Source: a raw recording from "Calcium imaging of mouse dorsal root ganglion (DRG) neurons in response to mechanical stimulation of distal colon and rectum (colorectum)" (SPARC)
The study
The authors image dorsal root ganglia (DRGs) kept connected to the mouse colorectum ex vivo, to characterise how colorectal sensory neurons respond to mechanical and chemical stimuli and where they lie in the ganglia.

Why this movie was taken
It is one of many recordings collected across mice, ganglia, layers and stimuli; nobody chose it for what it shows. It films the L1 DRG of a 20.1-week male (saline group), layer 1. The stimulus, inferred from the file name, is probably graded colorectal distension (15 to 60 mmHg steps); onset times are not recorded. VGLUT2 sensory neurons express GCaMP6f (brighter when calcium rises); widefield. Only a small share of the neurons serve the colon. Top: fluorescence as deposited, reduced in size. Bottom: same field, aligned, each spot's rise over its baseline relative to its surroundings (black none, white 5%), lightly smoothed in space and time; whole-field changes are hidden, and focus shifts, movement or debris can light it up. Rings or crescents during tissue shifts are probably dust. 178 frames, about 32 s (timed from this mouse's other recordings); one in 18 of 3200 kept, so brief events may be missed. Scale not recorded.

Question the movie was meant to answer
Do any neurons in this ganglion change calcium during the recording, and if so, where, when and for how long?

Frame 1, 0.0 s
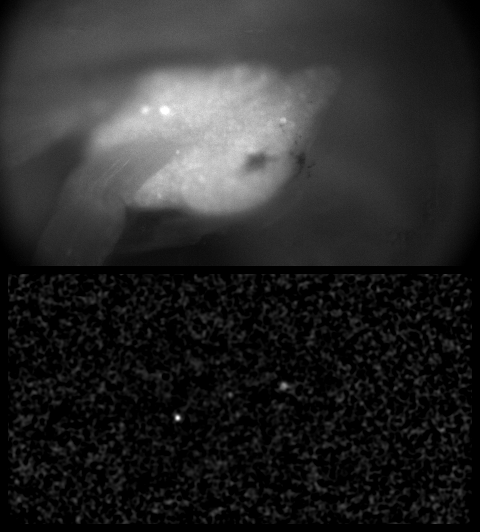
This is an L1 dorsal root ganglion, a packed cluster of sensory neuron somata whose axons run out to the body and centrally toward the spinal cord. The pale, striated strap entering the cleft at one end is probably nerve or root, its axons contributing less GCaMP6f signal than the crowded cell bodies. A colonic afferent normally turns wall stretch into spikes at its ending. When those spikes invade the soma, voltage-gated channels admit calcium and GCaMP6f brightens, rising quickly and decaying over hundreds of milliseconds or longer. The probable distension steps would test which few somata here receive input from the colon.

The ganglion is mostly quiet, but not entirely. A small soma-like spot at the cleft's edge, beside the fibre tract, is already well above its own baseline, and a second, weaker one is raised near the opposite margin; a third, between them, barely exceeds noise. The first probably reflects a neuron caught during or after firing, either spontaneous or already driven. The second lies close to dark debris, so movement could contribute. Neither of the two brightest cells, near the ganglion's tapering end, shows a rise, so heavy expression or steadily high calcium, possibly from injury, is a fair guess. The brighter of them is saturated in the fluorescence image, so a response there could go unseen.

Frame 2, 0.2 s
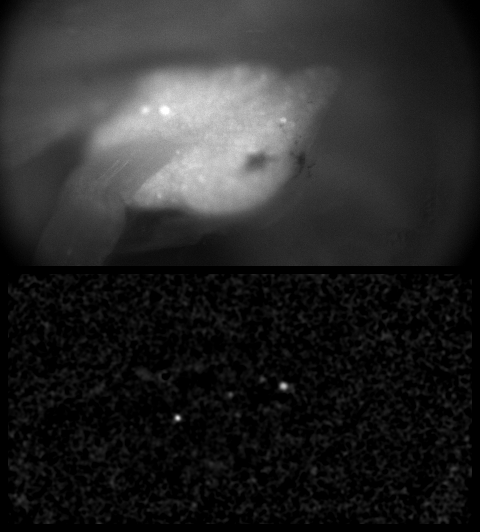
The neuron near the margin opposite the fibre tract is still gaining calcium. Its signal climbs from weak to nearly the level of the cleft-edge cell within 0.2 s, staying compact, in place and matched to a small bright soma in the raw view. That is what GCaMP6f would show if spikes were still arriving, or if the dye were still catching up with a burst just before. A rise confined to one soma fits firing better than tissue sliding past the nearby debris, which I raised earlier, and the ganglion as a whole neither shifts nor changes sharpness measurably here, so whole-tissue movement is an unlikely cause.

The cleft-edge neuron stays high, perhaps slightly lower, so its calcium is being sustained or cleared slowly. The cell between them remains faintly raised, and a weak spot has appeared beside the rising neuron, too dim to call. With stimulus timing unknown, spontaneous firing and a colonic response both remain possible.

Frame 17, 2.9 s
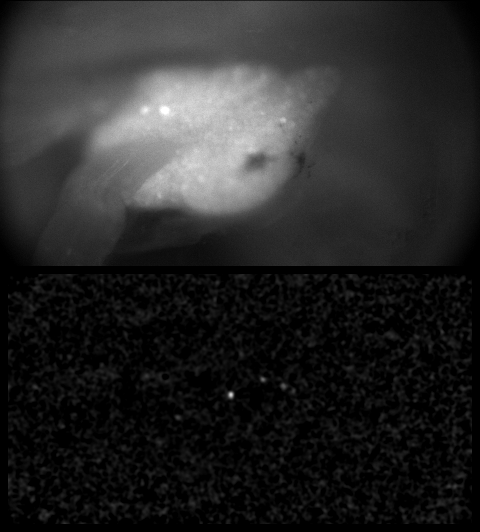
At least three neurons are firing on their own schedules, probably in repeated short bursts. The marginal neuron's calcium peaks near 0.7 s, falls by 1.4 s, climbs again by 2.5 s and is nearly gone at 2.9 s. That last drop, within about 0.4 s, suits GCaMP6f reporting a burst that ended, with calcium then pumped out or buffered. The cleft-edge neuron fades by 1.1 s, partly recovers around 2.0 s, then sinks to a trace, so its early high signal was not sustained. The neuron between them, near noise at first, rises around 1.1 s, subsides, and is now the most active.

These signals rise and fall out of step in fixed places, which argues against tissue movement and against one shared drive timing them all. Ongoing spontaneous discharge seems likelier, though colonic afferents firing irregularly during a held distension could look similar. The weak spot beside the marginal neuron now persists across several frames and is probably a fourth, weakly active cell.

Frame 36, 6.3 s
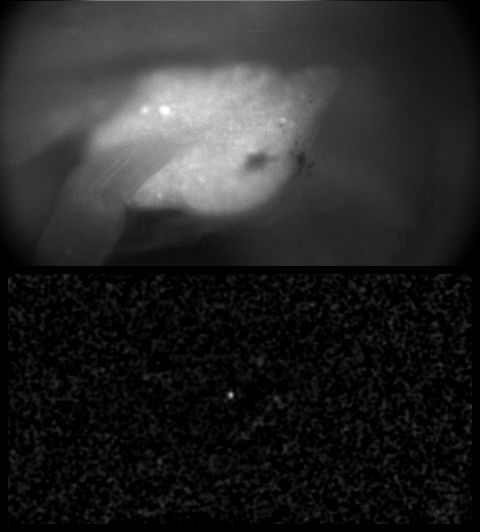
One neuron now carries almost all the detectable activity. The cell between the cleft edge and the opposite margin stays well above baseline from 2.9 to 6.3 s, but not as a flat plateau: its calcium peaks near 3.7 s, falls by nearly half by about 5.6 s, then climbs again by 6.1 s. Clearance alone can only lower calcium, so the rebound points to renewed or faster spiking. GCaMP6f usually decays within about a second after a brief burst, so several seconds of raised signal probably means repeated spikes keep reloading the soma, although this cell may also clear calcium slowly.

The others go quiet at different times. The marginal neuron is lost in noise by about 3.3 s and a weaker cell beside it follows by about 4.3 s, while the cleft-edge neuron lingers as a trace to about 4.7 s. Sustained firing could come from a slowly adapting colonic afferent under held distension, but tonic spontaneous discharge fits equally well without an onset time. A small soma where the lobe meets the fibre tract begins a weak rise near 5.8 s. Faint smudges near the debris are too weak to count as responders.

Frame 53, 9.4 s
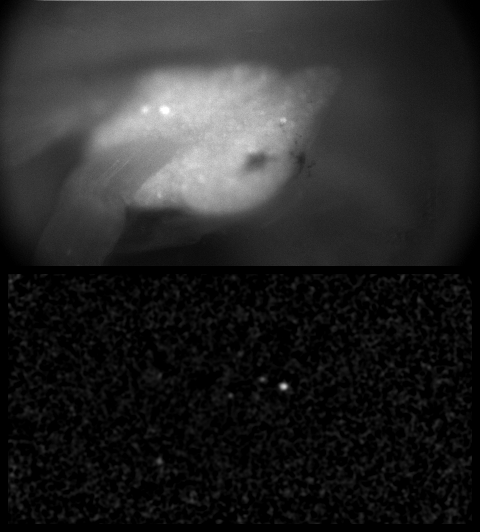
The activity passes from one neuron to another, consistent with cells that each discharge intermittently. The marginal neuron, almost silent since about 3.3 s, climbs from near nothing at 8.9 s to the strongest signal in the ganglion at 9.4 s. Such a steep rise, confined to its small bright soma, fits a fresh burst opening calcium channels faster than pumps can clear the calcium. Meanwhile the middle neuron runs down to a weak remnant by about 8.3 s, so its spiking has probably slowed or stopped, with residual calcium clearing.

A different small soma, where the lower lobe meets the fibre tract and well apart from the silent cleft-edge neuron, reaches a weak peak near 7.3 s, dips around 8.4 s and recovers by 9 s. A weak cell next to the marginal neuron flickers from 7.4 s, and another toward the margin stays faintly raised from about 6.9 to 8.3 s. A broader, softer rise between the middle neuron and the two brightest cells peaks near 8.0 s and fades, possibly a deeper, out-of-focus soma. Because these episodes are staggered, spontaneous firing remains likelier than one common distension step, though differing thresholds could also stagger responses.

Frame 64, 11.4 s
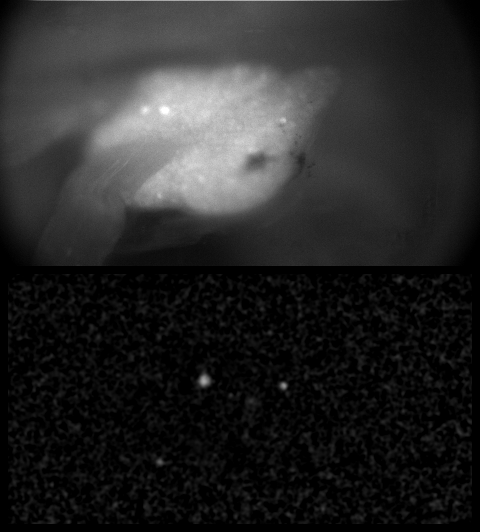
A further neuron, between the middle cell and the two brightest cells, starts a strong calcium rise: barely visible at 10.7 s, clear by 11.0 s and the largest signal at 11.4 s. A climb over roughly 0.7 s suggests spikes arriving in a train, each adding calcium before the last is cleared, rather than one spike. Its footprint is wider than the marginal neuron's, so it is probably a larger or slightly deeper, blurred soma. It lies about where the soft rise peaked near 8.0 s, which strengthens the idea that a real cell made it.

The marginal neuron stays high until 9.8 s, sinks into noise by 10.7 s, then fires again by 11.4 s, supporting repeated bursts separated by clearance. Its restart overlaps the new cell's onset; one such overlap could be chance or shared input. The soma at the corner of the lobe and fibre tract holds a weak, steady signal, while the cleft-edge neuron shows no clear activity and the middle neuron is nearly silent. The faint haze near the debris remains too weak to interpret.

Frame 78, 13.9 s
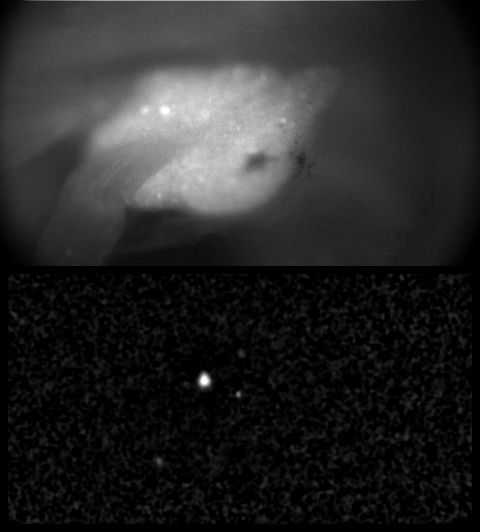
The broad neuron between the middle cell and the two brightest cells is probably firing in a sustained train. Its calcium keeps climbing from 11.4 s, reaches the 5% display ceiling by about 13 s and holds there to 13.9 s, so its true peak is hidden. Seconds of build-up with no decay mean calcium entry is at least matching clearance, unlike the marginal neuron, which stays active to 12.7 s, fades at 13.0 s and is silent by 13.6 s. Their overlapping onsets last time were therefore followed by very different time courses, which weakens the case for a shared drive.

A small cell at the cleft side of the dark debris, not seen active before, appears at 11.6 to 11.8 s, peaks near 12.5 s and fades into noise by 13.6 s, as one short burst would do. Another small soma, immediately beside the now quiet middle neuron but distinct from it, emerges around 12.3 to 12.7 s and keeps gaining calcium. The soma at the corner of the lobe and fibre tract remains weakly active; the cleft-edge neuron at most flickers near 13.0 s. A faint spot beyond the broad neuron, on the side away from the cleft, shows at 13.9 s; weak signals at the same place near 2.5 and 9.0 s make a real, intermittently active cell more likely.

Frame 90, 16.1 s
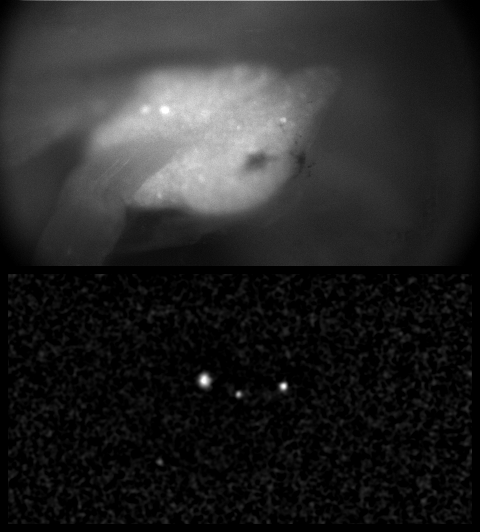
The marginal neuron starts another burst while the broad neuron's long train may be beginning to ease. The marginal soma is silent at 13.9 s, faint at 14.3 s, at or near the display ceiling from 15.0 to 15.7 s and dimmer by 16.1 s. That build-up over about 0.7 s suggests several spikes adding calcium faster than it is cleared, and the irregular gaps between its episodes show no fixed rhythm.

The broad neuron stays at the ceiling until about 15.5 s, then dims very slightly, so calcium entry may have fallen just below clearance. The small soma beside the middle neuron keeps gaining calcium until about 15.7 s, then levels off. The corner soma by the fibre tract stays weak, and the cleft-edge neuron is quiet.

The faint spot beyond the broad neuron persists to 14.6 s before fading, so it is probably a real, weakly active cell. A weak site farther along the margin rises from 14.6 to 15.7 s together with the marginal neuron. It is not the neighbour that flickered earlier, which is silent throughout, so the overlap could reflect shared input, coupling or chance.

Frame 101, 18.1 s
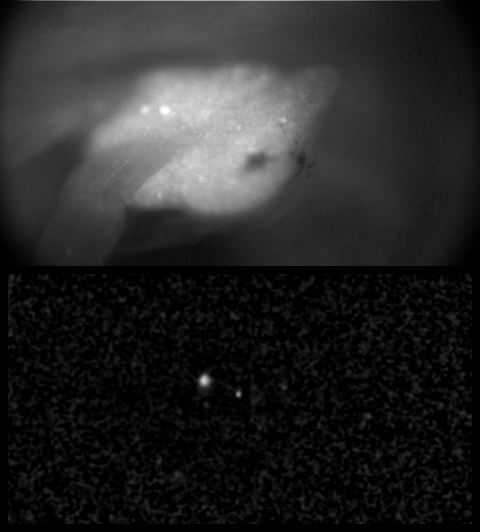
The marginal neuron's burst ends while the broad neuron unloads calcium far more slowly. The marginal soma is still strong at 16.4 s, a little over half as bright by 16.8 s and lost in noise by 17.4 s, as expected if its spikes stopped and pumps and buffers cleared a modest load. The broad neuron falls from the display ceiling to about 3.5% by 17.7 s, then levels off and remains the strongest signal at 18.1 s. Both cells carry the same indicator, so GCaMP6f's own kinetics cannot readily explain the gap. The broad cell is probably still firing at a lower rate, or clearing a larger load slowly; in dissociated sensory neurons, a shoulder or plateau during recovery is taken as a sign of mitochondrial calcium buffering [PMC3481352].

The small soma beside the middle neuron loses about a third of its signal between 16.4 and 17.3 s, then partly recovers by 18.1 s, so it is probably still spiking at a varying rate. The corner soma by the fibre tract sinks toward noise, and the cleft-edge neuron only flickers near 17 s. A faint spot between the broad neuron and the fibre tract, seen at 17.0 and 18.1 s, is too weak to call.

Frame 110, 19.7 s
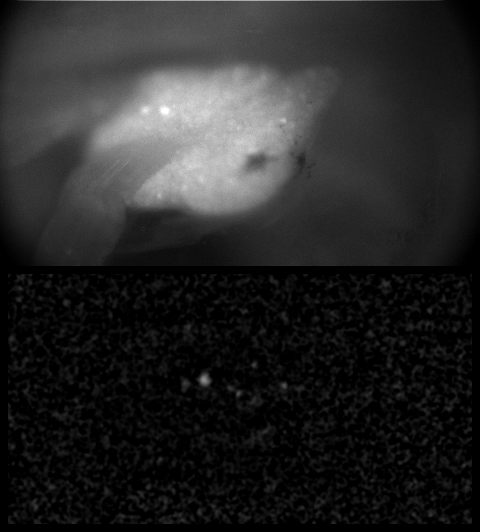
The two long-active neurons are losing calcium at different rates. The small soma beside the middle neuron fades steadily from 18.1 s, to roughly half its level by 19.5 s, so its train has probably slowed or stopped. The broad neuron holds its level, even gaining slightly near 18.8 s, until about 19.2 s, then dims by about a third by 19.5 to 19.7 s. That hold suggests continued spiking rather than clearance of an old load alone.

The cleft-edge neuron itself revives briefly, showing from 18.4 to 18.8 s and gone by 19.2 s, a short episode like a brief burst. The soma at the corner of the lobe and fibre tract fades toward noise, ending a weak rise that lasted more than 10 s. The marginal neuron returns weakly at 19.5 s, about 2 s after its last burst.

Several dim patches appear around these cells at 19.5 to 19.7 s. The ganglion's position and sharpness do not change measurably, so a focus shift is not an obvious cause, but the patches barely exceed noise and I would not count them as a recruited group.

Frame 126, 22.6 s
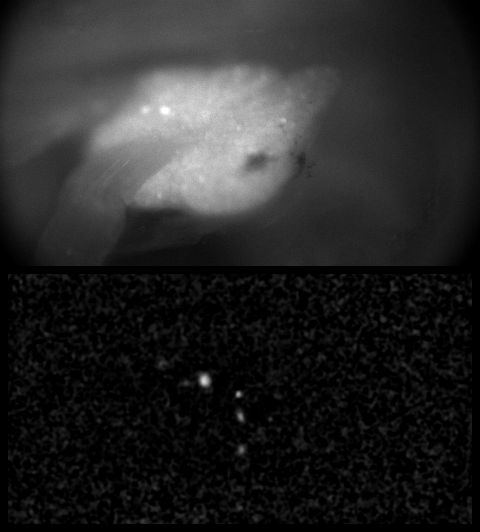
The broad neuron goes back to net calcium gain, so its long decline did not mark the end of firing. Its signal is lowest near 20.6 s, about 2% above baseline, then roughly doubles to about 4% by 22.6 s, still short of the display ceiling. Clearing an old load could only lower calcium, so renewed or faster spiking is the likelier cause. The tissue shows no measurable change of focus over the dip.

The small soma beside the middle neuron also reverses its fade, strengthening from 20.2 s and staying active, probably through repeated spiking. The cell at the cleft side of the dark debris, which gave one short burst near 12.5 s, fires again: it shows at 21.0 to 21.3 s, nearly vanishes at 21.7 s and returns stronger at 22.6 s. Its signal is elongated, so two adjacent somata may contribute. A new site, in the lobe past the debris, emerges at 22.0 s and strengthens, and is compact enough to be a cell.

The marginal neuron is silent at 20.2 s, returns weakly from 21.7 to 22.1 s, and is lost again. More cells are active together now, but their onsets remain staggered, so a distension step is possible, not shown.

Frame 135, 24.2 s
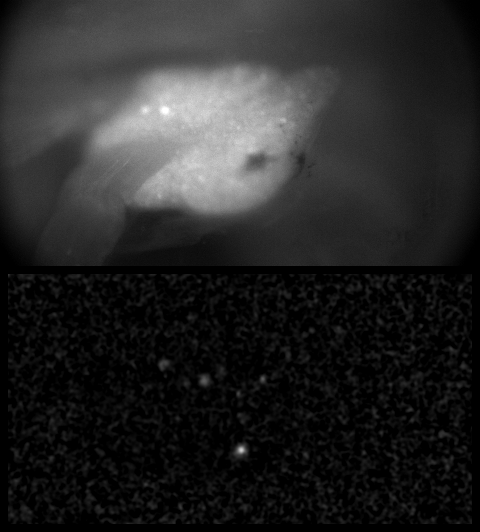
The lobe neuron past the debris goes into net calcium gain as the others unload. Its compact signal climbs steadily from 22.6 s to become the strongest in the ganglion at 24.2 s. A rise lasting over 1.5 s, from an onset at about 22.0 s, suggests a spike train rather than one spike, and settles that this is probably a real cell.

The broad neuron holds until about 23.1 s, then loses more than half its signal by 24.2 s, so its firing has probably slowed sharply or stopped. Because it can unload this much in little over a second, its slow earlier decline was more likely continued spiking than slow clearance. The small soma beside the middle neuron and the elongated debris-side site fade together by 23.5 s; shared timing could mean common input or chance.

A weak site close to the two brightest cells stays raised. Another, beside the broad neuron toward the fibre strap, has been faintly raised since about 20 s and stays so, though light from the broad neuron could contribute. The marginal neuron's neighbour, last clearly active near 10 s, returns at 24.2 s.

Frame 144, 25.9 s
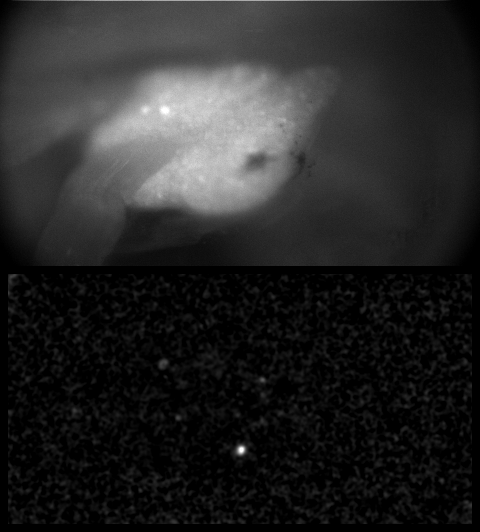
The lobe neuron past the debris now carries most of the ganglion's activity. Its calcium rises further after 24.2 s, reaches about the display ceiling by 24.8 s and shows no decay through 25.9 s, nearly 4 s after onset. The broad neuron lost most of its signal faster than that, so spikes are probably still arriving here, although the ceiling hides any change in rate. Its signal stays compact and fixed, so tissue movement is unlikely to explain it.

The broad neuron's remnant is lost by about 25.3 s, consistent with its train having ended and the remaining calcium being cleared. The faint site beside it, toward the fibre strap, persists to 24.8 s and then fades; it now stands apart from the dimming broad neuron, so it is probably a separate weakly active cell, and not the spot I left uncalled at 17 to 18 s, which lay elsewhere.

The cleft-edge neuron revives weakly from 24.6 s and peaks near 25.3 s. The marginal neuron's neighbour fades by 24.8 s and reappears at 25.9 s, while the marginal neuron itself is silent. The site near the two brightest cells persists, now ring-like: cytosolic indicator around a dim nucleus is possible, but so is a shift or dust artefact.

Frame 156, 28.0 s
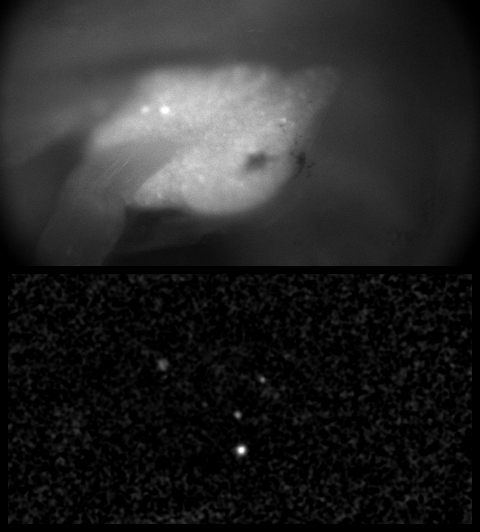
The lobe neuron keeps its calcium load topped up while a few small somata switch on and off around it. Its signal stays at or near the display ceiling to 28.0 s, almost 6 s after onset, so spikes are probably still arriving. Unusually slow clearance is possible, since no decay has yet been seen in this cell.

A small soma on the cleft side of the dark debris emerges near 26.9 s and strengthens to 28.0 s, almost touching the cell that flashed there at 22.6 s. It is compact and gains calcium over about a second, as a modest spike train would produce, and two neighbouring somata would account for the elongated signal seen there earlier. The marginal neuron's neighbour is weak at 26.6 s, then returns from 27.3 s and sharpens, which supports a real cell firing intermittently. The cleft-edge neuron fades by about 27 s.

These opposite trends again argue against one shared drive. The site near the two brightest cells strengthens slowly but loses its ring shape, weakening my dim-nucleus reading; with no measurable shift of the tissue, a blurred, deeper soma is possible.

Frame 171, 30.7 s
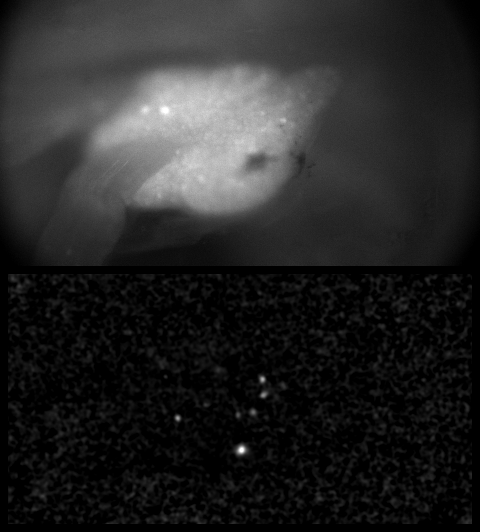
Several small somata gain calcium within about 2 s, the closest this ganglion has come to group activity. The marginal neuron returns at 28.9 s, stays weakly active and nearly vanishes by 30.7 s. The cleft-edge neuron emerges around 29.2 s and keeps strengthening. The marginal neuron's neighbour brightens from about 29.3 to 30.4 s, and a compact site sharpens between it and the debris. Another soma appears at the debris edge by 29.8 s, just as its cleft-side neighbour fades. The broad neuron also rekindles weakly for about half a second near 28.3 s, and a small spot between it and the fibre tract, at the place I left uncalled at 18.1 s, rises near 29.1 s, so that is probably a real cell. Short spike trains starting at different times would explain this.

A distension step recruiting afferents with differing thresholds is possible, but so is coincidence. The ganglion's position and sharpness stay essentially constant, and the rises come with opposing falls, so a focus shift is an unlikely cause of the cluster.

The lobe neuron remains near the display ceiling more than 8 s after onset, so prolonged spiking or unusually slow clearance both remain possible. The site near the two brightest cells fades from about 28.4 s and is lost by 30.7 s, its origin unresolved.

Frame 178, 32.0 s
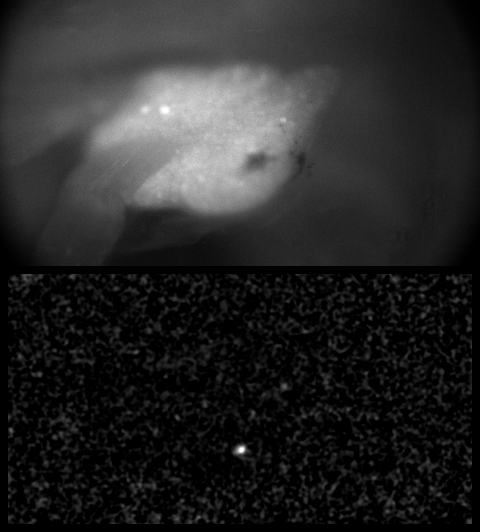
The late cluster of activity breaks up, with most of the small somata losing calcium as the marginal neuron fires again. The marginal soma rises from near nothing at 30.7 s to a peak around 31.4 s, then falls to about half of that by 32.0 s, as a short burst followed by clearance would produce. Its neighbour, the compact site between that neighbour and the debris, the debris-edge soma and the cleft-edge neuron all dim, at different rates; the neighbour pauses in its decline near 31.4 s, and the debris-edge soma barely changes until the last moments. Their spiking has probably slowed or stopped, although the last frame is noisier, so weak activity could be hidden there.

The opposing trends weaken the case for a common distension step. The lobe neuron is still strongly loaded almost 10 s after onset, so the recording ends before its decay can separate tonic firing from slow clearance. Overall, a few scattered neurons change calcium, for about a second to many seconds, and mostly out of step. Spontaneous discharge would explain that, but without stimulus times a colonic origin remains untested.

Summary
DRG neurons carry signals from body and organ endings toward the spinal cord. Spikes invading a soma admit calcium, and GCaMP6f brightens. Here a few scattered somata change calcium while most of the ganglion stays quiet. The marginal neuron fires in repeated episodes of up to about 3 s, peaking near 0.7, 2.4, 9.7, 12.6, 15.0-15.7 and 31.4 s. The middle neuron is raised from the start to about 9.5 s, with a peak near 3.7 s and a rebound near 6.1 s. The broad neuron has a soft rise near 8 s, starts strongly at 10.7 s, stays active for about 14 s with a dip near 20.6 s, and is lost by about 25.3 s, apart from a weak return near 28.3 s. A small soma beside the middle neuron is active from about 12.5 to 23.5 s. The lobe neuron starts at about 22.0 s and is still high at 32.0 s.

Smaller somata flicker around them, several together near 30 s. The cleft-edge neuron is active at the start, near 18.5 s, near 25 s and from 29.2 s; a separate soma at the corner of the lobe and fibre tract is weakly raised from about 6 to 18 s. The marginal neuron's neighbour is active early, near 9 to 10 s and again after 24 s.

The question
Yes, some neurons change calcium, and the movie answers where, when and for how long partly. Compact, fixed signals make the marginal, broad, lobe, middle and cleft-edge neurons convincing, along with the small soma beside the middle neuron and the marginal neuron's neighbour. The debris-side cell, active near 12.5 s and again at 21 to 23 s, recurs in one place and is probably real. Several other sites, including the corner soma and the one near the two brightest cells, are weaker. The ganglion shows no measurable shift or focus change large enough to explain the clear signals. Episodes last from about a second to 14 s. The lobe neuron's duration is cut off by the recording's end, the display ceiling hides true peaks, and frame thinning hides brief events.

In a shear-flow recording of the same layer, the marginal and cleft-edge neurons again show irregular episodes, while the broad and middle neurons show none. Ongoing discharge is therefore the likelier reading for the first pair. The second pair could be distension-driven or simply silent then. In a similar preparation, distension was given in 5 s steps of 15 to 60 mmHg [PMC6513768]; without onset times here, no response can be matched to a step.

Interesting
1. The marginal neuron repeatedly loads and clears calcium within seconds, while the broad and lobe neurons hold it far longer. This could mean different firing patterns or different clearance. The broad neuron loses most of its signal within about 2 s at the end of its train, which favours sustained spiking for it; the lobe neuron's decay is never seen. I am confident of the contrast, not its cause. Paired soma recording and imaging, then blocking mitochondrial uptake, would separate them.

2. Activity appears without an evident common trigger, so some neurons may be spontaneously active, perhaps from dissection injury, or may serve other tissues. In rats, cutting one spinal nerve quickly produced spontaneous firing in an adjacent ganglion [PMC6529466]. I am moderately sure the activity here is mostly unsynchronised and unsure of its origin. In inflamed mice, lidocaine on the nerve silenced spontaneous calcium activity in the ganglion [PMC11017743]; recording here before and during distension, then blocking the peripheral nerve, would show whether spikes arise at endings or within the ganglion. Colonic retrograde tracing would identify targets.

3. Of the two brightest cells, the dimmer shows no clear transient. The brighter is saturated in the fluorescence image throughout, so its calcium cannot be judged. They could express much indicator, hold high calcium or be damaged; this is a guess. A shorter exposure, a viability dye, a calcium-independent reference and a high-potassium challenge would distinguish these.

